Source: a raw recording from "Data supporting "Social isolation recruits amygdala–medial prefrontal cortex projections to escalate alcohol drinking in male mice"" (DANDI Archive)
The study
Neurons of the basolateral amygdala or medial prefrontal cortex are imaged by head-mounted miniscope through a GRIN lens, before or during social isolation, in a cued two-bottle drinking task or a resident-intruder task. In prefrontal recordings, amygdala axon terminals were stimulated with light on some trials or days. The collection was made to ask how isolation and this pathway affect drinking and neural responses to alcohol and social contact.

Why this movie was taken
It is one of many recordings, not chosen for what it shows, and may be uneventful. Freely moving male mouse Cohort13b-M3-2, during social isolation; 10% sucrose versus water session, prelimbic cortex. GCaMP7f brightens when a neuron is active. Left: background-filtered fluorescence. Right: each pixel minus its 25th percentile in the clip, a difference and not dF/F. The clip is a 59.7 s excerpt (200 frames, about 0.3 s apart, each averaging 3 raw frames). Cue, stimulation and lick times could not be aligned, so none can be assigned. The source is 8-bit and looks band-pass filtered; no motion or bleaching correction was added. Scale unknown; the picture may be rotated or mirrored.

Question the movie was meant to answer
Which prefrontal cells change in brightness during a cued drinking session in an isolated mouse, when, and where in the field?

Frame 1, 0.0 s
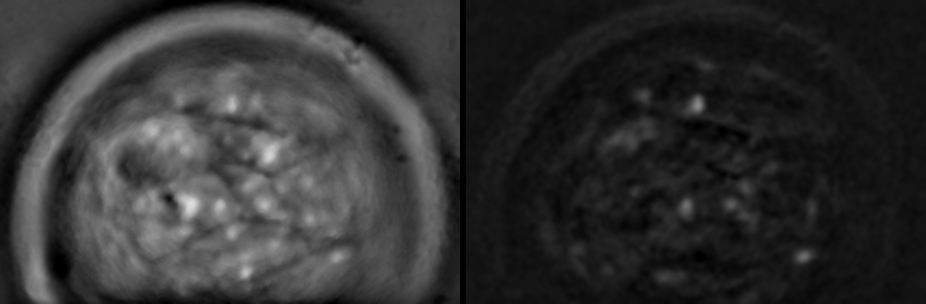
The prelimbic cortex of this isolated mouse is sparsely active as the excerpt opens, with a few neurons above their own low level and most near it. Prelimbic neurons, probably mostly pyramidal cells though the labelled type is not stated, combine input from the amygdala, thalamus, hippocampus and other cortex, and their output helps shape reward seeking and choice. When such a cell fires, calcium enters through voltage-gated channels and binds GCaMP7f; the reporter brightens quickly and fades over a fraction of a second to seconds, so each signal sums recent spikes. Here it asks which cells change during a sucrose-versus-water session, without telling us when the mouse was cued or licked.

Bright, compact cell bodies sit in a hazy background of out-of-focus cells and neurites, crossed by dark lines that are probably blood vessels absorbing light. Several of the brightest cells barely appear in the difference view, so their brightness is mostly steady: high resting calcium, strong expression or good focus. The clearest elevated signals come from a cell just beyond a long vessel, two cells in the central group and one near the lens margin. A broader, weak elevation beside the large rounded dark area could be neuropil, overlapping cells or slight tissue movement. One frame cannot show whether these signals are rising or decaying.

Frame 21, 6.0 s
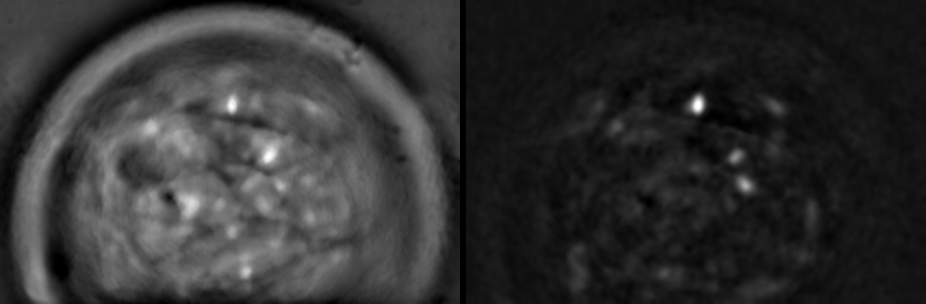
A few prelimbic neurons fire in repeated bursts while others wind down, so the active set shifts rather than the whole population rising. The cell beyond the long vessel jumps within about half a second at the start, near 2.4 s and again after 5.4 s, and fades smoothly after the first two jumps. Bursts followed by calcium clearance would give this pattern, and the tissue moves too little for focus to be a likely cause. A neighbouring central cell, already weakly elevated at 0 s, climbs in steps near 2.4 and 4.8 s and is still strong at 6 s, which suggests repeated spiking adding calcium faster than it is removed. The bright cell just above it brightens briefly with the first step, fades, then jumps more strongly by 6.0 s, so its resting brightness did not mean it was inactive.

Near 2.4 s and again close to 6 s, at least two of these cells rise within a few tenths of a second. They might share input, but two near-coincidences cannot show that. A cell at the vessel's far end fires briefly at 3.0 to 3.6 s. The other two central cells and the margin cell elevated at the start dim over 3 to 6 s, consistent with slower firing and calcium clearance. Nothing here can be linked to drinking.

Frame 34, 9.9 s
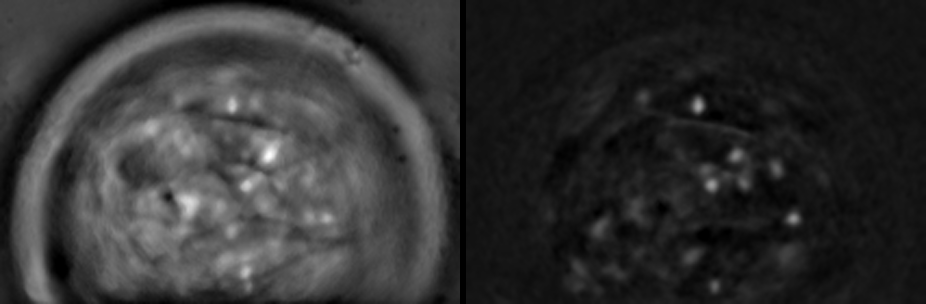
The active set turns over again: the cells that led at 6 s wind down while others start. The cell beyond the long vessel peaks near 6.3 to 6.6 s and then fades smoothly to 9.9 s, without the earlier waxing and waning. The central cell that had been building crests around 6.6 to 7.2 s, then falls for about 3 s. Both declines fit reduced firing, with calcium being cleared while perhaps a few spikes continue. A neighbour deeper in the field's centre gives only a brief transient, rising at 6.6 s, peaking near 7.2 s and gone by 8.7 s, probably a single short burst.

A second cell beyond the vessel rises by 7.5 s and holds. A cell toward the lens edge switches on between 7.8 and 8.7 s and stays elevated. By 9.9 s another central cell appears abruptly, and the bright cell above it, never back at its low level since its burst near 6 s, rises again. Such fast onsets suggest bursts, perhaps from shared input. A bright line along the vessel shows the tissue shifted slightly, so the weaker, diffuse late patches may not be activity.

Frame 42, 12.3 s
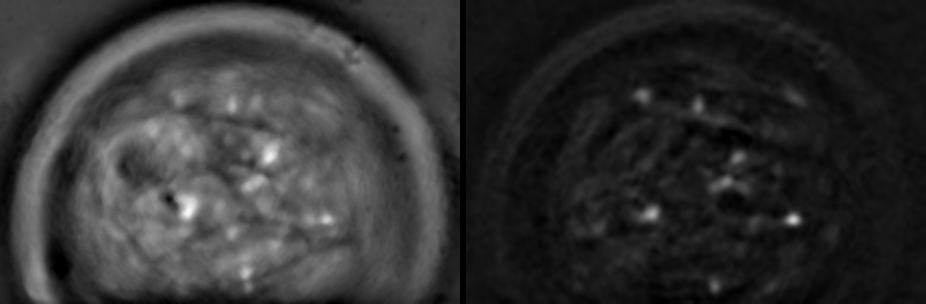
Prelimbic activity keeps passing between small sets of neurons, with decaying and newly active cells side by side. The cell beyond the long vessel continues its slow fade, and most of the central group weakens by 11.4 s, as expected if firing has slowed and calcium is being cleared. A neighbour beyond the same vessel does the opposite: only moderately elevated at 9.9 s, it steps up by 10.5 s and holds, so its spiking probably continues. These opposite courses in nearby cells argue against a shared drift in focus.

A compact cell on the lens-edge side of the central group dips briefly, then climbs from about 11.4 s to become the strongest signal, suggesting renewed firing. At 12.0 to 12.3 s, the large bright cell beside the small dark spot rises quickly, again showing that a bright resting cell can be recruited. The lens rim now shows in the difference view, so movement may inflate this rise, and the late central arc is doubtful as activity.

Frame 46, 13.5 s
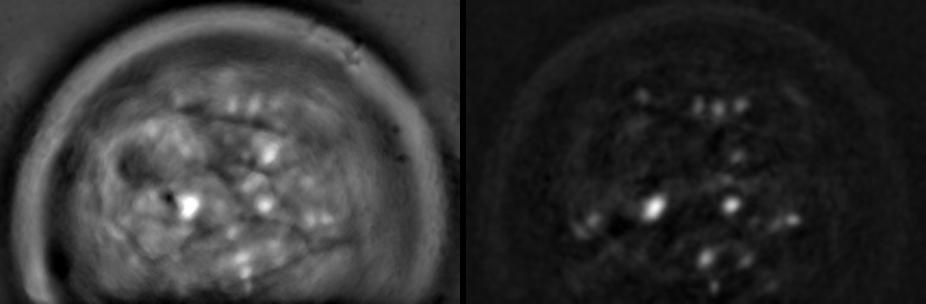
Several prelimbic neurons are recruited within about a second, a more clustered onset than the earlier handovers. The large cell beside the small dark spot keeps brightening to 13.5 s, while the rim signal that made its rise doubtful has mostly gone by 12.9 s. Its climb is therefore probably real, with sustained spiking adding calcium faster than the cell clears it. A compact central cell, below its low level at 12.3 s, emerges by 12.9 s and is among the strongest at 13.5 s. A cell near the cropped edge follows a similar early course but levels off, with a weaker neighbour rising later.

Beyond the long vessel, two cells join an already active one at about 12.9 and 13.5 s, while the long-elevated cell there keeps fading. The lens-edge cell that led at 12.3 s also declines, so this is not a field-wide brightening. Shared excitatory input could explain the clustered onsets, but coincidence remains possible. Part of the central arc is undiminished at 12.6 s, when the rim has already weakened, and then halves in about 1.5 s, which looks more like calcium decay than movement.

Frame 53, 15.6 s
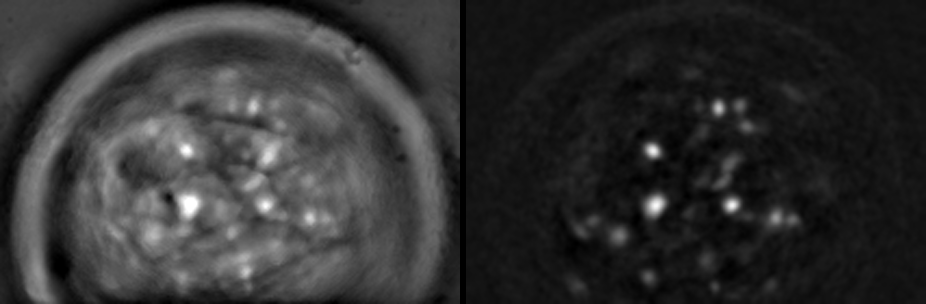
A second group of prelimbic neurons becomes active while the cells recruited near 13 s pass their peak. The large cell beside the small dark spot and the compact central cell are strongest around 14.1 to 14.4 s; by 15.6 s the large cell has lost about a quarter of its rise and the compact cell less. Their firing has probably slowed rather than stopped, since calcium is falling gradually. The cell near the cropped edge fades further, along with its weaker neighbour.

Beside the large rounded dark area, a cell barely above its low level at 14.4 s is clearly up by 15.0 s and still climbing at 15.6 s, consistent with a burst followed by further spikes. Over the same second, weaker signals rise in a neighbour of the lens-edge cell, in a cell near the cropped edge, and then in one beyond the small dark spot. Shared input could recruit such scattered cells, but their staggered onsets do not require it. The elongated central arc returns with little rim signal, so neurites or overlapping cells become more plausible, although local movement remains possible.

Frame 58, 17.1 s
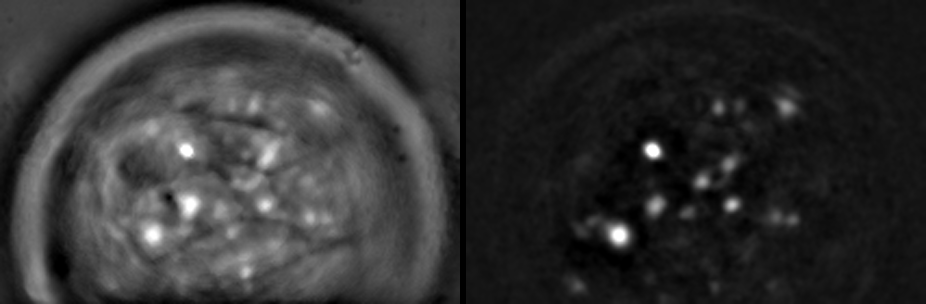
The prelimbic neurons that joined last become the dominant ones, while the earlier group winds down. The cell beyond the small dark spot, weak at 15.6 s, climbs steeply from about 16.2 s and is among the brightest by 16.8 to 17.1 s, and the cell beside the large rounded dark area keeps building. Both rises outlast a single fast onset, so spiking probably continues and adds calcium faster than it is cleared. The dark surround of these cells probably comes from filtering and is not evidence of inhibited neighbours.

The large cell beside the small dark spot, the compact central cell and those beyond the long vessel decline, consistent with slower firing. A separate cell nearer the lens margin emerges from 16.5 s.

The doubtful central arc now separates into two compact signals, one appearing from 15.9 s while the arc's lower limb fades. That favours active cell bodies over local movement, at least for those two spots.

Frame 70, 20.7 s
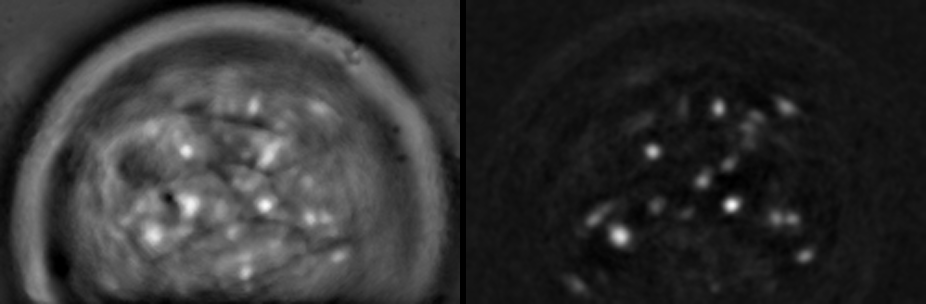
The two prelimbic neurons that dominated at 17 s wind down while others take over. The cell beside the large rounded dark area peaks near 17.1 s and the one beyond the small dark spot near 17.7 s, and both still keep about half of their rise at 20.7 s. A decline this slow suggests spiking tapers off rather than stopping, though slow calcium clearance could contribute. A compact cell in the central group does the opposite, jumping at about 18.9 s to a peak near 19.5 s and easing only slightly, probably after renewed firing.

Between 19.5 and 20.1 s several scattered cells brighten almost together: one beyond the vessel near the lens margin, a diffuse patch by the vessel's end, a cell toward the margin across from them, the lens-edge cell, and one of two neighbours beyond the vessel. The active area is the largest so far. Shared input is possible, but so many active cells would also coincide by chance, and the second of the two neighbours stays faint, so that pair is not locked together. The two former arc spots persist as compact signals while fading, which further supports cell bodies. An elongated streak beside the dimming cell builds over about 3 s while the rim is quiet, so an active neurite or elongated cell is likelier than tissue shift.

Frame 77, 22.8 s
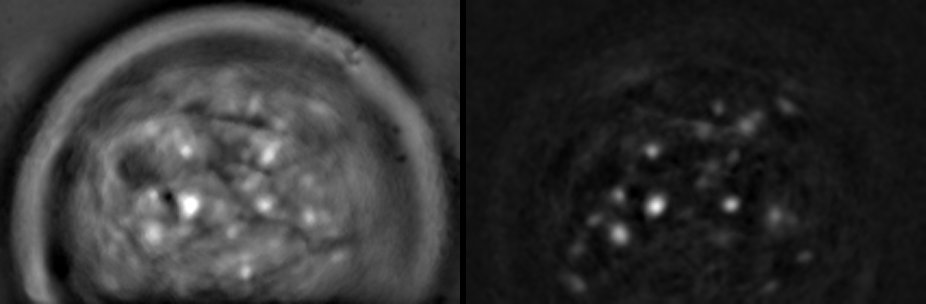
The large prelimbic neuron beside the small dark spot fires strongly again, roughly 8 s after its earlier peak, while most of the previously active set winds down. It stays only weakly elevated through 21.6 s, is strong by 22.2 s, peaks near 22.5 s and has barely dimmed by 22.8 s. That steep rise suggests a burst, with calcium still high afterwards. A smaller cell on the opposite side of the dark spot follows, barely up at 22.2 s and clear at 22.5 s. They may share input, but the staggered onsets do not establish it.

The compact central cell, the one beyond the small dark spot and the one beside the large rounded dark area fade gradually, and the lens-margin cell loses more than half of its signal, consistent with slower firing and calcium clearance. The elongated streak also dims. A line along the vessel reappears from 22.2 s, indicating slight tissue movement, so the weak late patches near it may not be activity.

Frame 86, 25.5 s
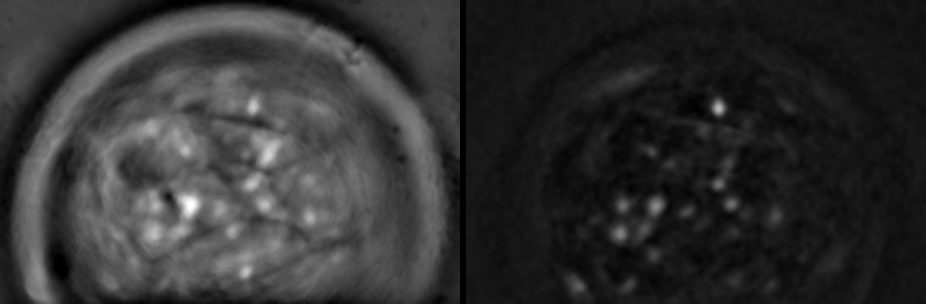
Two prelimbic neurons on opposite sides of the long vessel become active almost together but then diverge, while the earlier set winds down. Both are weak at 22.8 s and clearly up by 23.4 s. The one on the central side loses about two thirds of its rise by 25.2 s, consistent with a short burst followed by calcium clearance. The one beyond the vessel stays high, dips slightly near 24.6 s and is strongest at 25.2 s, so it probably fires again.

The large cell beside the small dark spot, its bright neighbour across the spot and the cell beside the large rounded dark area dim gradually, suggesting tapering firing. The smaller cell across the dark spot keeps fading, and a different cell just next to it switches on by 25.2 s. This is a handover between neighbours, not a second burst in one cell.

A compact central cell appears at 25.2 s and weakens by 25.5 s, together with an elongated streak above it. Another streak, beside the large cell, brightens at 24.0 to 24.3 s. The rim is quiet throughout, so active neurites or elongated cells are likelier than movement, although the vessel line is faintly visible.

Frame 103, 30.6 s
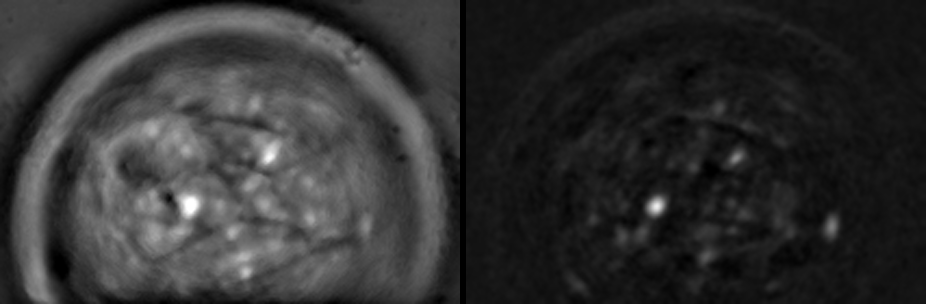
The large prelimbic neuron beside the small dark spot fires strongly for a third time, about 8 s after its last peak. It dims until about 28.5 s, creeps up, then jumps after 30.0 s to be the brightest signal by 30.6 s, suggesting a burst. Three episodes are too few to establish a rhythm.

Before that, activity passes through other cells. The streak beside this neuron brightens by 26.1 s and fades over about 3 s, so the fast rise and slow decay now favour an active cell or neurite over movement. The bright elongated central cell rises at about 26.4 s and again from 27.3 s, and peaks by 28.8 s before easing, probably because it keeps spiking. The cell beyond the long vessel peaks near 27.0 s and then declines, while one across the vessel comes on twice and fades by 29.7 s. A lens-margin cell builds in steps from 27.3 s and is still strong at the end.

Many weaker cells fade gradually over the last 2 s, most of it before the rim and vessel reappear at 30.6 s, so reduced firing and calcium clearance explain their loss better than movement.

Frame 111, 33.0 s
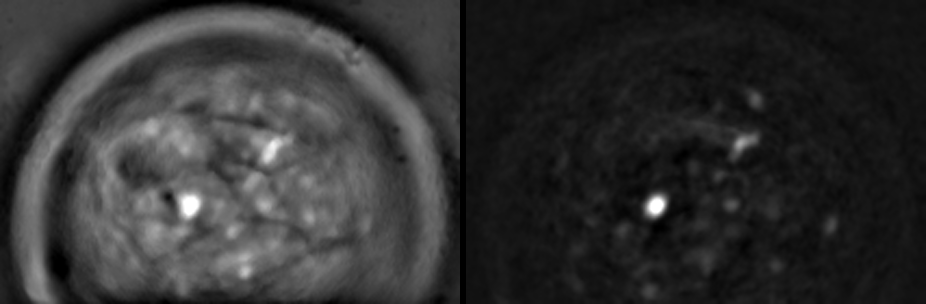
The large prelimbic neuron beside the small dark spot probably keeps firing, so this third episode outgrows its onset. It brightens further from 30.6 s to about 31.8 s, holds through 32.1 s and is only slightly weaker by 33.0 s. Calcium therefore accumulated for about a second before entry and clearance came close to balance. Its core is clipped in the display, but its flanks make this its largest episode so far.

Most of the field stays quiet, and the lens-margin cell fades steadily as calcium clears. The rim signal is largely gone at 30.9 s, yet few weak cells recover, which again points to reduced firing.

The elongated central cell keeps dimming without a break. From 32.1 s a separate signal appears between it and the vessel, peaks near 32.7 s and gains a side branch by 33.0 s. Because it has its own onset, an adjoining cell is likelier than renewed firing of the elongated one, and the branch may be a dendrite or a third cell. The vessel line reappears then, but the signal outlasts it. A cell beyond that vessel also emerges by 32.1 s and persists, while a compact central cell rises modestly.

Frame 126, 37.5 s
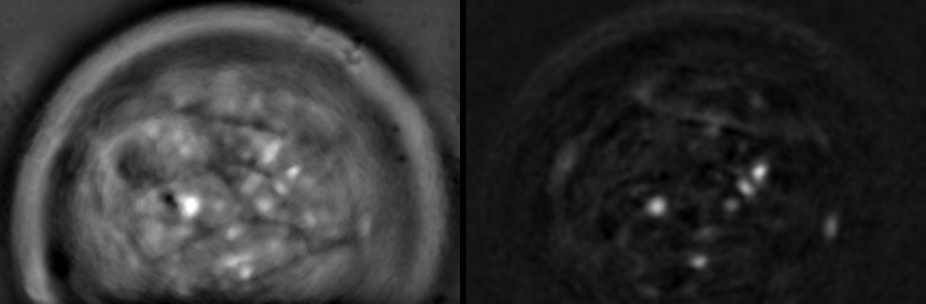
Prelimbic activity passes from the large neuron beside the small dark spot to newly recruited cells. Its third episode tapers from 33.6 to 37.5 s without renewed brightening, so calcium clearance now outpaces entry, perhaps with some spikes continuing. A faint extension toward the dark spot at 36.0 to 36.6 s could be a neurite, a neighbour or slight movement.

The lens-margin cell, nearly faded at 33.6 s, fires again: it is strong by 34.5 s, holds to about 35.4 s, then declines slowly. A cell near the cropped edge brightens sharply between 36.0 and 36.6 s and is already weaker by 37.5 s, suggesting a short burst.

Two adjacent central cells are clearly active by 37.5 s, with only a diffuse patch there at 36.6 s. One of them is the cell that built up in steps before 7 s, now recruited again. The rim and vessel lines have returned, but both cells also brighten sharply in the filtered fluorescence, so movement alone is unlikely. Shared input is possible.

The vessel-side signal and its side branch fade together beside the dimming elongated cell. Their separate onset makes an adjoining cell likelier than one branched neuron.

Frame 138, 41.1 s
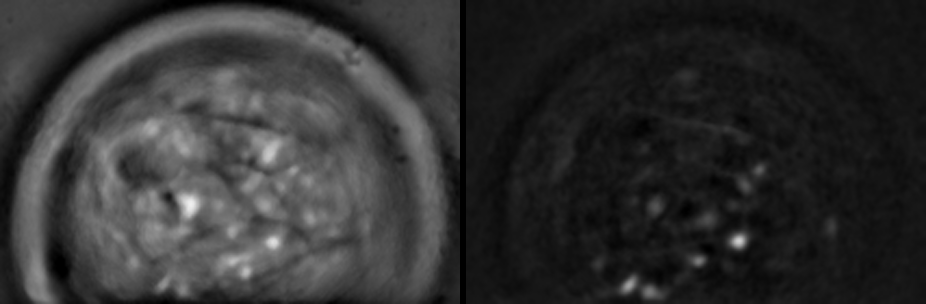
Prelimbic activity moves toward the cropped edge as the earlier cells wind down. The two adjacent central neurons peak by about 38.1 s, then fade almost in parallel to weak signals by 41.1 s. This supports a brief, nearly coincident burst followed by calcium clearance, and shared input remains possible. The large neuron beside the small dark spot and the lens-margin cell also dim steadily, with no sign of renewed firing.

Two neighbours at the cropped edge switch on together by 38.7 s and stay high, so they probably keep spiking. The cell just above them, active since before 37.5 s, dips near 39.3 s, strengthens by 39.9 s and weakens again, suggesting a second burst.

Another cell in the lower central group fires in two steps: it appears by 39.3 s, eases until 40.5 s, then jumps to the strongest signal at 41.1 s. The vessel line returns from 39.9 s, but this compact rise is also clear in the filtered fluorescence, which favours a fresh burst over movement.

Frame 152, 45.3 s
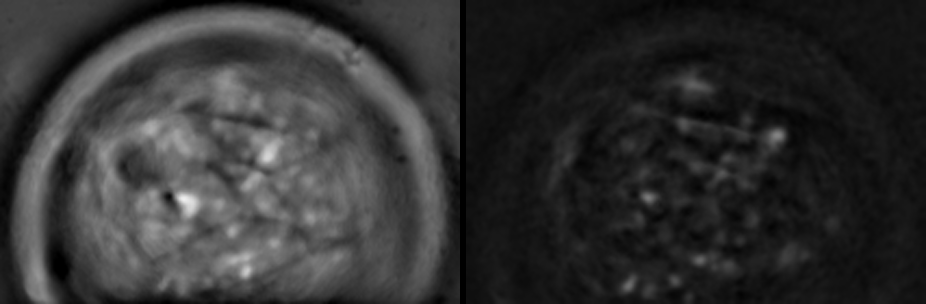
Prelimbic activity keeps moving between cells. The lower central neuron that led at 41.1 s fades gradually to near its low level by 45.3 s, as expected if its burst ended and calcium is being cleared. A neighbour dims until 41.7 s, then rises sharply by 42.6 s, alongside a smaller cell at the cropped edge and another near the lens margin. Their near-coincident onsets could reflect shared input.

A different neuron, lying between the large neuron and the small dark spot, now fires. It is near its low level at 42.6 s, strong by 43.2 s, peaks near 43.5 to 43.8 s and has lost about half of its rise by 45.3 s. Its centre is nearly a cell body away from the large neuron's, and that spot had no burst of its own during the large neuron's three episodes, so this is not a fourth one. The large neuron itself stays weak and keeps fading, which leaves no steady 8 s rhythm. A compact neighbour on the other side fires briefly near 43.8 s.

A spot at the long vessel's far end emerges by 45.3 s, probably a cell, but the rim and vessel lines make the fine network nearby doubtful.

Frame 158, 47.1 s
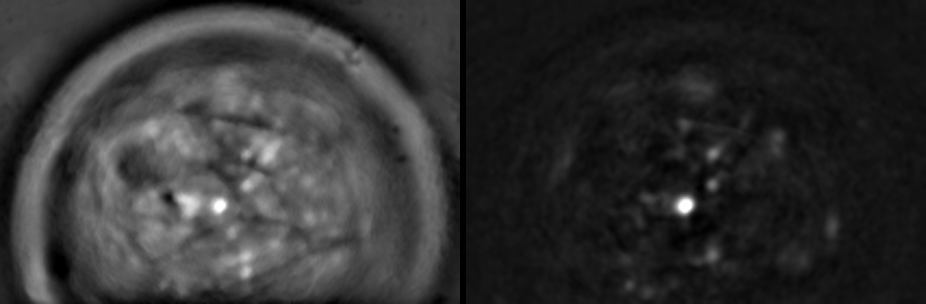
One prelimbic neuron, beside the large neuron on the side away from the small dark spot, now dominates the field. It is barely above its low level at 45.3 s, clear by 45.9 s and brighter at each step to 47.1 s. A climb lasting over a second suggests a spike train adding calcium faster than it is cleared. It stands out equally in the filtered fluorescence, so movement is an unlikely cause, although display saturation may hide its final size.

A nearby central cell behaves differently: it switches on by 45.6 s, peaks at 45.9 s and then decays, consistent with a shorter burst. Another cell just above it becomes clear only at 47.1 s, and a lower central cell rises by 46.2 s before easing. These staggered onsets do not require shared input.

The neuron between the large neuron and the small dark spot keeps fading, and the large neuron itself stays near its low level. The spot at the long vessel's far end stays compact at 45.9 s while the vessel line weakens, supporting a cell, then declines.

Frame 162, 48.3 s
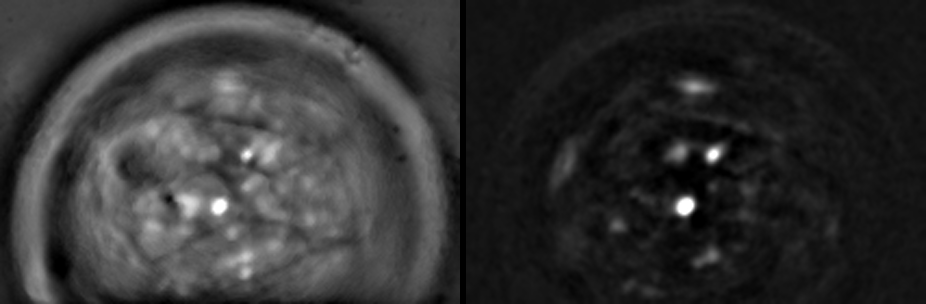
The prelimbic population recruits several scattered neurons while the dominant cell goes on gaining calcium. That cell, beside the large neuron, is clipped in the display, but its flanks keep brightening until about 48.3 s, so its spike train probably continues. The central cell that had just become clear above the brief burster strengthens through 48.0 s and stays high, also in the filtered fluorescence, which suggests repeated spikes. Its tapered side could be a dendrite or an adjoining cell. A neighbour on the same side of the long vessel appears at 47.4 s, dips, then recovers by 48.0 s, probably with renewed firing.

By 47.7 s, two elongated signals near the lens margin and a small cell beyond the small dark spot also rise. The elongated ones are probably cells stretched by lens aberration, and most of their rise precedes the clearer rim and vessel lines at 48.3 s. Shared input could contribute to these clustered onsets. Meanwhile, the brief burster and the cells toward the opposite margin fade, so this is not a field-wide brightening.

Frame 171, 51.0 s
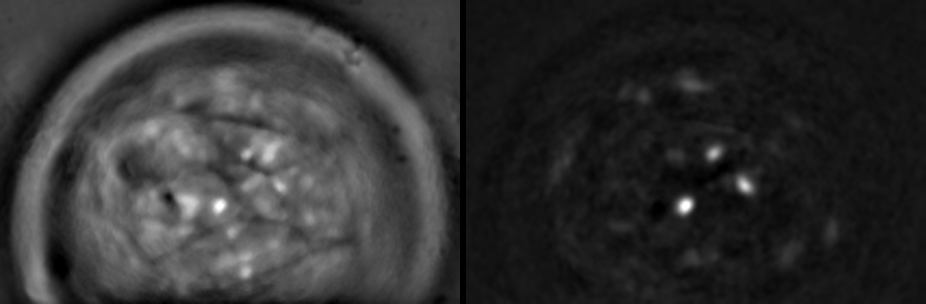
The dominant prelimbic neuron finally winds down while a central cell that led early in the excerpt is recruited again. The dominant cell, beside the large neuron, loses almost half of its rise from 48.6 to 51.0 s but stays strong, so calcium clearance now outpaces entry, perhaps with some spikes continuing. The central cell above it fades in much the same way, whereas its diffuse neighbour loses most of its signal by 49.2 s, suggesting that its renewed firing was brief.

The recruited cell is the one that built up in steps before 7 s and fired with its neighbour near 38 s. This time that neighbour stays quiet. The cell is moderately up at 48.6 s and strong by 49.2 s, eases until 50.4 s, then brightens again at 50.7 s. That sequence suggests two bursts, and its second rise comes as the rim and vessel lines weaken, which argues against movement.

The elongated lens-margin cells dim over the same period. Weaker spots toward the opposite margin are clearer from 49.8 s and may be active cells. The large neuron dips below its own low level by 51.0 s, consistent with little firing, although filtering could deepen the dip.

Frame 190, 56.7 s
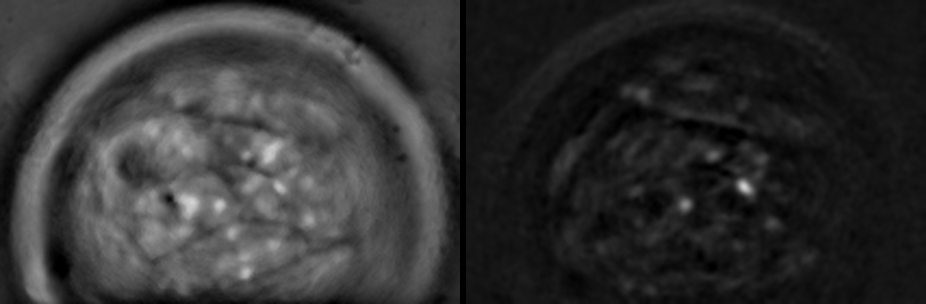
The prelimbic neurons that dominated earlier wind down, while one central cell fires again. The dominant cell beside the large neuron dims from 51.9 to 54.9 s and is weak by 56.7 s, as calcium clearance outpaces entry. The central cell nearer the long vessel brightens briefly at 51.9 s, then fades. The one farther from that vessel instead eases until 54.0 s, climbs by 54.9 s and peaks near 55.8 s, probably with a fresh burst; its rise begins before the strongest movement signals.

Past the small dark spot, one cell is active at 52.8 s and its neighbour takes over by 54.0 s, peaking near 54.6 s. The first is almost gone by 55.5 s and the second is fading, suggesting short, staggered bursts. A cropped-edge cell also rises by 52.8 s and decays.

The large neuron's dip widens through 54.9 s even as its bright neighbour dims, so filtering around that neighbour alone is a poorer explanation; low firing is likelier, though inhibition is not shown. Rim and vessel lines make the late diffuse texture doubtful as activity.

